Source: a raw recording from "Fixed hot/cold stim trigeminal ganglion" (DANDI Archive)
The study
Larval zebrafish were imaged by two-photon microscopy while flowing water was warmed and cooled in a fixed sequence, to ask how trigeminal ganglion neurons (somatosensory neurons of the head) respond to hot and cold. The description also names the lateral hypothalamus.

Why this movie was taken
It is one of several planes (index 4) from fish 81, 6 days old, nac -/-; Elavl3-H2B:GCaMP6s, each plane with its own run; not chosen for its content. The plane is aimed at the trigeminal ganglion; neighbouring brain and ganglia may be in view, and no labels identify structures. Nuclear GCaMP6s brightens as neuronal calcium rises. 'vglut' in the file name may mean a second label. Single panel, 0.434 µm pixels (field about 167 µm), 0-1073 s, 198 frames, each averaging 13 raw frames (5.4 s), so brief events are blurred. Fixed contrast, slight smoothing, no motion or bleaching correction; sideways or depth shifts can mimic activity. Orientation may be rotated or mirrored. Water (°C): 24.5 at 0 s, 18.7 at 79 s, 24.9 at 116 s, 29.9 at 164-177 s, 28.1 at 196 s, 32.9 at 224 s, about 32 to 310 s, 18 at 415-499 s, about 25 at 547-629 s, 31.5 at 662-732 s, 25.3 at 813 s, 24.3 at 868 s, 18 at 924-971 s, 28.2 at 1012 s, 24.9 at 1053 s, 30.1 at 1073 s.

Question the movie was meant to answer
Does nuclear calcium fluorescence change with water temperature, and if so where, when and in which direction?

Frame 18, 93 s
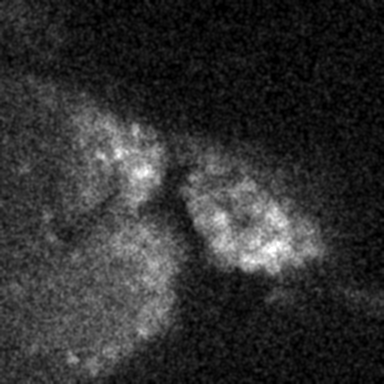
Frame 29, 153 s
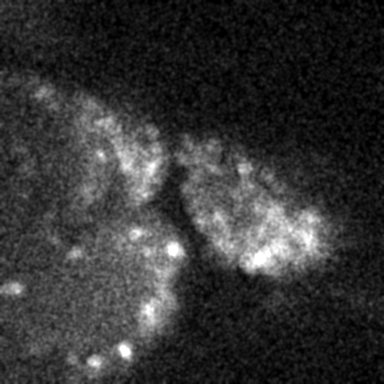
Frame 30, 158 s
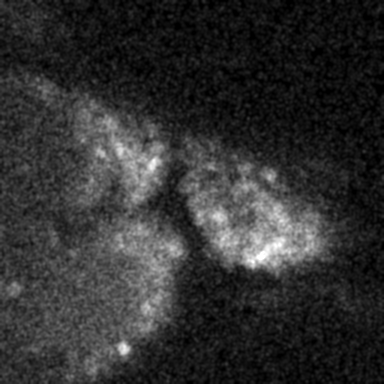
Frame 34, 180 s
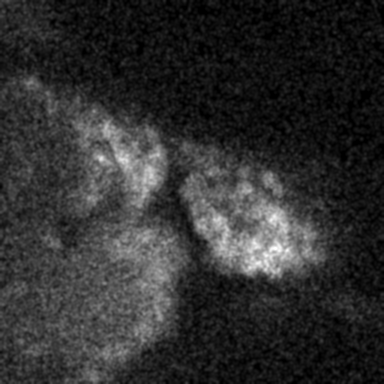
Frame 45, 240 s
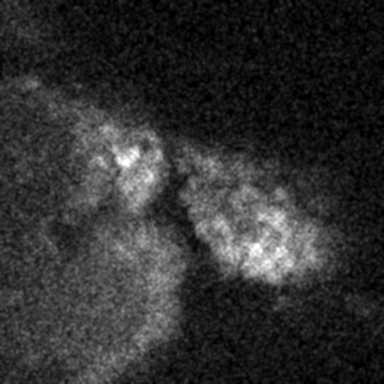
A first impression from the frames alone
An unidentified lobe cell stays active through steady cold in all three cold periods. Frames: the nucleus peaks at 76-82 s, is high from about 381 to 507 s, and is brilliant at 920-986 s. It falls on each rewarming, to background by 539 s and steeply at 991 s. Unlike the ramp-sensitive ganglion cell, it stays bright while water is held at 18 °C. Inference: a tonic cold reporter, which could be a sensory neuron of a second ganglion or a brain neuron that receives and integrates cold input. Its identity is not given by the background.

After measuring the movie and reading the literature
One nerve cell stays bright throughout held cold
In one young zebrafish, a single nerve cell at the edge of a cell cluster beside the presumed face-sensing ganglion lit up in all three chills, stayed lit through both periods of held cold and dimmed on each rewarming, although a shift in imaging depth could not be completely ruled out.

The test that matters most came out incomplete: whether the nucleus is dark when the tissue is at the same depth but warm. A lenient texture match found many warm frames with the cell dim. A stricter one found none for early hold 2, two for hold 3, and 67 for late hold 2, where the cell averaged 0.30 (5 of 67 above 0.5) against at least 0.83 in cold; none passed the median criterion. Depth change is therefore unlikely but not excluded.

What is seen is one nucleus at the outer edge of the lobe beside the presumed trigeminal ganglion. It brightens in 3 of 3 chills, stays bright through 2 of 2 holds at about 18 °C and returns to baseline after rewarming. The contrast is twice the largest value given by sliding the trace against temperature. The background shifts during hold 2 while the cell stays bright, which a nucleus visible only at one exact depth would not do. Its neighbours behave differently, but some of that may itself be depth change.

Averaging to 5.4 s cannot manufacture an 85 s plateau. Display clipping does flatten it: most core pixels are saturated. The flank shows that the hold is real, with a slight late sag. The first chill is too brief to test persistence.

The cell is not shown to report cold level alone. In the cooling from 32 °C it is already raised at 29-24 °C, even after regressing out a warm-active neighbour, and reaches half-height at 23.4 °C rather than 19-20 °C. This rests on one cooling.

Such steadiness is rare here: 3 of 38 cold-window lobe candidates in four planes of one fish stayed above half through both holds, one in this plane and one each in planes 0 and 1. None is proved to be the same cell, the other two also dim when hot, and the nearest nucleus in plane 2 adapts. Two other fish could not be tested.

Identity and mechanism are untested. An adjoining cranial ganglion lies beside the trigeminal one, but a marginal brain neuron is also possible. Sustained and transient cool responses are known in mouse cortex and in the skin afferents cited there (PMC9946826). What may be new is a single candidate in larval zebrafish; I found no report of this dataset in the open literature searched. A z-stack during cold and warm holds, unclipped data and a ganglion marker would decide it.

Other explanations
(1) A permanently bright nucleus brought into the plane by cold, about 12%. For: tissue moves with temperature; texture differs between early hold 2 and every warm frame (best 0.75 against 0.79 within the hold); the static spot also varies (about 0.4-0.8), dipping in early hold 2; B and C may partly be depth effects, so their different time courses are weak evidence. Against: leniently matched warm frames are dim; the cell stays bright as texture shifts within hold 2; in-plane positions overlap (y -0.8 to 1.7 in hold 2, -1.7 to 0.8 in hold 3, 0.2 to 1.8 at 25 °C). 
(2) Indicator brightness changing with temperature, about 2%: it would be global. 
(3) Flow or valve mechanosensation, about 5%: flow was not recorded; PMC10423815 finds anterior lateral line afferents prefer ramps. 
(4) A cooling-rate cell with slow decay, about 5%: no clear decay over about 70 s at constant cold, but a fall within 10-15 s of rewarming in cooling 3. In favour: the early rise in cooling 2. 
(5) Arousal-driven persistence: not testable without behaviour.

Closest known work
Nearest opened: PMC9946826 (passages). Mouse insular and S1 neurons divide into transient and sustained cool responses, and it cites skin afferents with both dynamics. Same: sustained against transient cool coding. Differs: mouse cortex, about 10 s stimuli. Left as new: one candidate sustained cold cell beside the larval zebrafish trigeminal ganglion, during 47-85 s holds. 
PMC10423815 (opened, passages): larval zebrafish lateral line, trigeminal and auditory neurons; mechanical stimuli; no thermal stimulus in the passages read. 
PMC5868122 (opened, passages): ganglion anatomy; no thermal physiology in the passages. 
PMC12633415 (opened, passages): trpa1b+ zebrafish trigeminal neurons, AITC, CBD and noxious heat; no cooling series seen. 
PMC7468449 (opened; only references matched): not used. 
PMC5025543 (abstract only): larval behaviour to cold. 
From memory, untested: zebrafish trigeminal heat ON and OFF neurons.

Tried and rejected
My first depth match took the best pair against the 25th percentile of pairs, which was too lenient; a check replaces it and leaves depth only partly tested. The 38 candidates were chosen automatically by cold-window contrast and include noise peaks and possible repeats of one cell across planes, so 3 of 38 is descriptive. Matching this cell in plane 2 failed: the lobe registers (NCC 0.81) but the nearest nucleus is several px off and adapts; planes 0 and 1 register poorly (0.42). Cross-fish claims were dropped. The claim that the ganglion cell G is only ramp-sensitive is only partly right: it rises late in both holds and is bright at the end of the third. A shifted threshold after warmth was dropped as a claim: it rests on one cooling. 
Processing: 5.4 s averaging and smoothing cannot create an 85 s plateau, but hide bursts or flicker and exact onsets. Fixed contrast clips the core and partly makes the flat top. No depth projection was used; rigid registration cannot correct depth.

